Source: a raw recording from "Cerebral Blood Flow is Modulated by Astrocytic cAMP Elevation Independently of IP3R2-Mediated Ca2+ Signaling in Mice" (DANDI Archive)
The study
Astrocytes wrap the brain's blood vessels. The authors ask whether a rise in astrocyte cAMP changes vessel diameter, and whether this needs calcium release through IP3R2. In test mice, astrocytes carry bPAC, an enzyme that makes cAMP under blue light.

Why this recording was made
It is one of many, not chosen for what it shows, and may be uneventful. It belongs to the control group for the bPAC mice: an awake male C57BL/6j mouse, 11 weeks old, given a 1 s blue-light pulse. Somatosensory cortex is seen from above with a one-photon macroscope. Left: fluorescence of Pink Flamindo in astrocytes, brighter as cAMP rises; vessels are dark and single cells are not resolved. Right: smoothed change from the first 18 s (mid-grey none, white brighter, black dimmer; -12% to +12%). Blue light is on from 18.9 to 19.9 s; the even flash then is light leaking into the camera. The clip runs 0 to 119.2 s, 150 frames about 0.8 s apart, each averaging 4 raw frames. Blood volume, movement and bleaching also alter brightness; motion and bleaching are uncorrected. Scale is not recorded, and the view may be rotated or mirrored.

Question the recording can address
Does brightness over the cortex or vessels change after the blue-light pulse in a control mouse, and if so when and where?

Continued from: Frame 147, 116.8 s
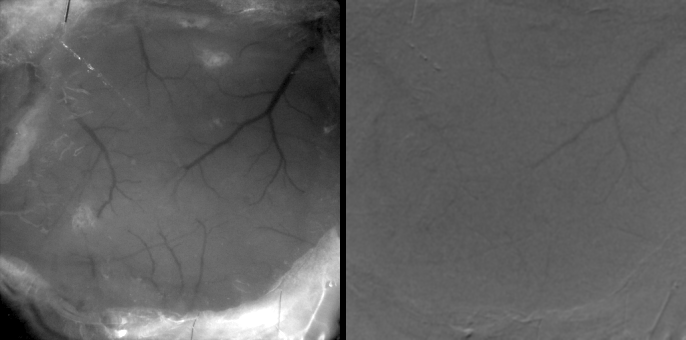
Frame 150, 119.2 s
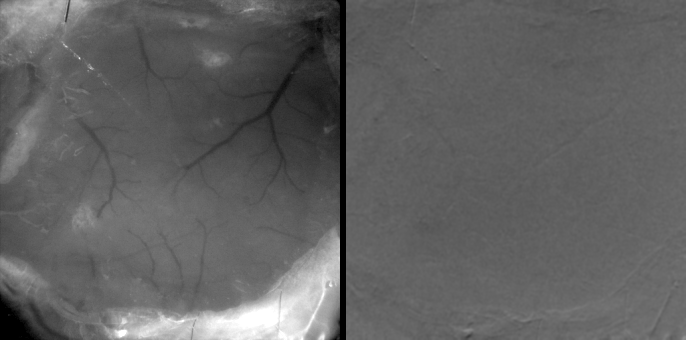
The cortical circulation recovers from its last dip, and the recording ends about 99 s after the pulse with little vessel contrast left. The largest pial trunk loses about a third of its darkening by 117.6 s, two-thirds by 118.4 s and nearly all by 119.2 s, with its side branch in step, so they have probably narrowed back toward resting calibre, or their blood has reoxygenated. By 119.2 s only a thin light line follows part of the main trunk, which could be slight narrowing or the slow drift of its wall. The smaller tree near the window edge instead keeps a thin dark trace at 118.4 and 119.2 s, as it did between 44.8 and 55.2 s, so a local shift or a later turn is possible there.

The parenchyma lifts slightly but stays evenly about 3% below baseline, and the trunk with it, consistent with bleaching plus changing capillary blood volume or illumination. Across this single trial, blue light left only a faint remnant of the flash at 20.8 s and no separable sustained dilation or cAMP-like rise; the brief swings before and after it resemble each other, though a small effect could be hidden among them.

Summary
Astrocytes fill the cortex and ensheathe its vessels. Their Pink Flamindo reports cAMP, but blood absorbs light, so the signal mixes cAMP with haemodynamics. Apart from the flash, the clearest changes were vascular. Separate pial trees brightened together at 1.6 to 2.4 s, dimmed at 8.8 s, and dimmed again from 12.0 s before partly recovering by 18.4 s, all before the pulse. Mild constriction or better oxygenation probably caused the brightenings, and dilation or lower oxygenation the dips. Lamp light dominated 19.2 s and left a residue at 20.0 s; a remnant of less than 1% over the beam centre at 20.8 s was essentially gone by 21.6 s. Similar swings followed, with vessels brighter than the tissue at 24.8 s, 37.6 to 38.4 s, 62.4 to 67.2 s, 84.8 to 95.2 s (the longest) and 113.6 s, and darker at 70.4, 97.6 and 116.8 s. Parenchyma moved with the vessels, about half a second later on average. It ended evenly about 3% below baseline, which bleaching, illumination or blood volume could explain better than falling cAMP.

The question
This movie answers partly. Brightness changed after the pulse, but nothing lasting and separable from lamp light or spontaneous fluctuation followed it. At 20.8 s a faint remnant copied the flash's profile, as it did in two other awake controls checked; brief photoactivation of the mApple-based sensor could explain it (PMC5544736, PMC11095934). From 21.6 to 36.0 s the vessels brightened briefly at 24.8 s and dipped weakly at 26.4 and 30.4 to 32.0 s, within the range seen before the pulse. Later swings spanned the trees but resembled those before it. No sustained dilation or cAMP-like rise appeared, as expected without bPAC; in a bPAC mouse of the same dataset the same pulse left the cortex about 13% brighter, and still about 10% brighter 20 s later. The flash hid any response during light, and a small effect could lie within the swings or the parenchymal drift. One trial cannot exclude it.

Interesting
1. Separate pial trees changed together within seconds, and the parenchyma trailed by roughly 0.4 to 0.9 s on average, clearly in some swings (12.0, 37.6 s) and not in others (85.6, 113.6 s). Surface vessels may lead capillaries under a shared drive. I am confident of the synchrony, less so of the lag, which is about one frame, or of the cause; tissue beyond the window also moved in step, so illumination may contribute. Faster imaging with a cAMP-insensitive red fluorophore, reflectance oximetry and pupil tracking would test this.

2. Three brightenings (1.6 to 2.4, 62.4 to 64.0 and 84.8 to 85.6 s) coincided with tiny sideways shifts in the same direction, while those at 24.8, 37.6 and 113.6 s had no clear shift. Brief activity might drive some swings. Locomotion dilates cortical arteries in other work (PMC7556878) but first empties large draining veins (PMC11931294), so vessel type matters, and defocus could contribute. Confidence is moderate for the coincidence, low for the mechanism. Body and whisker video with two-photon diameter measurements would help, with adrenergic block to test mechanism.

3. A long, faint vessel near the window edge stayed bright near 68.0 s and at 114.4 s after the trunks had faded, and was dark by 116.8 s. It may be a vein following arteries, but over the whole recording it shows no consistent delay. Confidence is low. Artery labelling, flow direction and lag measurements over many swings would settle it.

